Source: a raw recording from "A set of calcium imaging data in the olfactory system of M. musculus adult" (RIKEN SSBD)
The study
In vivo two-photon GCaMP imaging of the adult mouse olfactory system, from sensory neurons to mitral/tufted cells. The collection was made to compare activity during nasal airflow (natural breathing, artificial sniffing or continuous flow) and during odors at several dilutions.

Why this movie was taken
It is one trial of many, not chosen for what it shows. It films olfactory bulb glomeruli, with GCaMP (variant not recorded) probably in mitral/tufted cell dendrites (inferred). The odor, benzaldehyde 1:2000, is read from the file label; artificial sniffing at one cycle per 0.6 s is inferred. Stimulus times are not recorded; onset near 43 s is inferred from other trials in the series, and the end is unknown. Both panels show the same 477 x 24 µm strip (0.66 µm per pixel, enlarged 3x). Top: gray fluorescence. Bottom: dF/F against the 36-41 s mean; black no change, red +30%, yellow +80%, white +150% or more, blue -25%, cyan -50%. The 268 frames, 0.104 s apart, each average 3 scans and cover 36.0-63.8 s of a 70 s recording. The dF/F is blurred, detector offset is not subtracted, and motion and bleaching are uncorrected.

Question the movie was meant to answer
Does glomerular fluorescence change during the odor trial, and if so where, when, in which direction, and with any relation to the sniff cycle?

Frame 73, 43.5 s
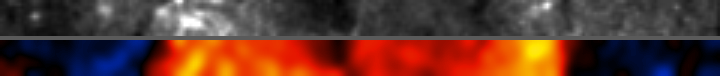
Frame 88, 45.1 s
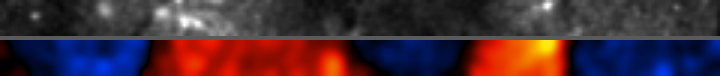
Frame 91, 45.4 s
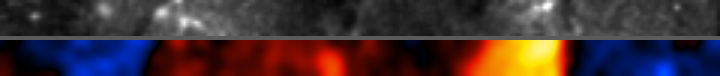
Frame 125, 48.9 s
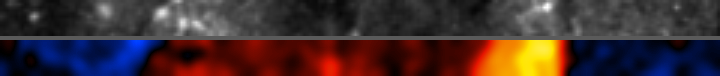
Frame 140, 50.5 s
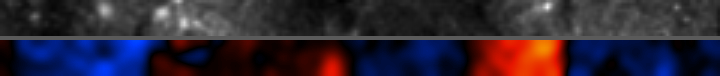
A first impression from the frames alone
Presumed odor removes the sniff pulse from one airflow-driven glomerulus but not from another. Before the response, the gap glomerulus and the middle one both pulse at about 0.6 s. During the response the gap glomerulus sits 10-14% below rest with almost no pulse, while the middle still swings about 8% either side of rest. Sniffing therefore continued, and the loss is specific to one glomerulus. The pulse amplitude collapses as well as the mean, which suggests the input is gated (presynaptic inhibition, or antagonism of the receptor's airflow or residual-odor response) and not just a subtracted tonic drive. The notes describe the loss but not whether it is divisive or a floor effect. The pre-odor troughs reached only 5-10% below rest, so the suppressed state lies at or below the old trough. That is what full removal of sniff-driven calcium would look like.

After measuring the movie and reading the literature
Odor silences the sniff rhythm of some glomeruli
In one trial, while the mouse presumably smelled benzaldehyde, a patch of the brain's smell-processing area that normally pulses with each sniff dimmed and lost about three quarters of its pulse, while another patch kept pulsing slightly earlier in each sniff.

Limits first: this is one odor trial with inferred timing, no second odor trial exists here, and the test separating gating from a calcium floor did not decide.

In this preparation several glomeruli brighten with each artificial sniff before any odor is presumed to arrive. Does the one left of the dark gap beside the fibrous glomerulus lose that rhythm during the response?

It does. Its pulse falls from 0.053 to 0.013 dF/F and its mean to -0.13; 15 of 17 response cycles are smaller than every one of 11 earlier cycles, and the separate gray panel gives the same ratio, 0.24. A small pulse remains. The fall is present in the first affected cycle, at 43.2 s, while the mean sinks over about 0.9 s. Near 55.4 s the glomerulus rebounds, with a pulse 1.4 times the original. Averaging three scans, the chosen baseline or the excerpt cannot produce this. In the airflow trial the pulse is kept at that time, though it falls to about 0.7 after the airflow response, so partial loss does not require odor.

Two parts of the first reading need correction. Two of four pulsing territories lose their rhythm, the other being the weak far-right one, partly contaminated by its bright neighbour. The middle glomerulus proves that sniffing continued but is no untouched control: it peaks 37 ms earlier during the response and briefly loses its pulse around offset.

Gating or subtraction? The remaining pulse resembles the original (r 0.95), but simulated subtraction with clipping gives r 0.95 too, so I no longer count this for gating. The weak second harmonic (0.11, against about 0.38 for clipping) leans to scaling, without an error bar. The suppressed signal lies below all earlier troughs, as a floor would give. Gating is thus possible and unproven.

The site cannot be read from dendritic calcium. Mitral/tufted suppression survives GABA-B block in the nearest paper I opened (PMC8578712), against presynaptic inhibition as the main cause; paired glutamate imaging favors reduced excitatory drive (PMC8059884). Receptor-level inhibition and suppression of external tufted cells remain open.

Odor suppression of ongoing mitral/tufted activity is known. What is left as new is the measured shrinkage of an airflow pulse in one glomerulus beside another that keeps its amplitude and shifts phase. The likely source, Iwata and colleagues 2017, was not readable and may show it. I score it as a clean, single-trial new case of a known kind.

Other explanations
1. Floor effect (a subtracted tonic drive clips the pulse). For: the suppressed range is wholly below the old trough; waveform correlation equals the clipping prediction. Against: low second harmonic. About 40%; it is still biological suppression, so it rivals gating and not the observation.

2. Complete loss, with the residual being scattered light from the fibrous glomerulus. For: it pulses during odor at 496+/-10 ms, near the residual's 477+/-8. Against: the residual does not rise toward it (0.0103-0.0140 over x 36-140). About 20%.

3. Focal shift, motion, or blood-volume change. Against: opposite signs side by side, fourfold pulse change with only ~13-20% dimming, rebound at offset, stable left image. Spot x 103 falls 5% while neuropil falls 25-27%. Weak point: far-right correlation does not recover (0.934). About 5%.

4. Sniffing stopped or weakened: middle and right pulse strongly at the same frequency. Under 1%.

5. Bleaching: recovery to +0.13. Under 1%.

6. Airflow change from valve switching: raised airflow keeps the pulse; lowered airflow was not tested, though the middle pulse did not shrink. About 6%.

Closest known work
Nearest opened: PMC8578712. Two-photon GCaMP6f in mitral/tufted apical tufts; suppressive glomerular responses, taken to be inhibition of ongoing spiking, persist under GABA-B block and vanish with APV+NBQX. Left as new: only the measurement that an airflow-driven sniff pulse shrinks to 25% in one glomerulus while another keeps its amplitude and shifts phase, in one trial.

PMC8059884 (opened): suppressive calcium responses nearly always with glutamate suppression below baseline; no airflow-pulse amplitude in the passages read.

PMC6597857 (opened): inhalation-linked suppression, including by clean air, and its dependence on baseline activity; cites Economo et al. 2016 for more suppression at 2 Hz (not opened).

PMC7378796 (opened): sniff-locking visible in GCaMP6f; odor inhibition in whole-cell recordings.

PMC13116878 (opened): basal glomerular activity partly airflow-driven.

PMC11908152 (opened): suppressed mitral/tufted glomeruli and a model with divisive presynaptic inhibition; no pulse analysis in the passages read.

PMC7335155 (opened, a check, word search matched nothing): by its abstract, antagonism in sensory axons for odor mixtures.

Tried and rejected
'Loss specific to one glomerulus': rejected, 2 of 4 pulsing territories lose it. 'Middle glomerulus unaffected': rejected. 'Scaled waveform proves gating': withdrawn; clipping predicts the same correlation, 0.95. Range-versus-mean slope as a divisive test: r 0.93 across epochs but 0.33-0.60 within, and only r 0.61 in the airflow movie, so not decisive. Residual purely scattered from the fibrous glomerulus: no spatial gradient. Mean fall as indicator decay: 0.87 s is slower than other decays (0.32-0.63 s).

Averaging and excerpting: averaging 3 scans (0.104 s) weakens a 1.67 Hz pulse by about 5% equally in all epochs (calculation, not a tool result), so cannot create the loss. The 36-41 s baseline and the unsubtracted offset cancel in the amplitude ratio within a region. Blur mixes neighbours over about 4 um only. The excerpt includes both onset and recovery; it omits the last 6 s.

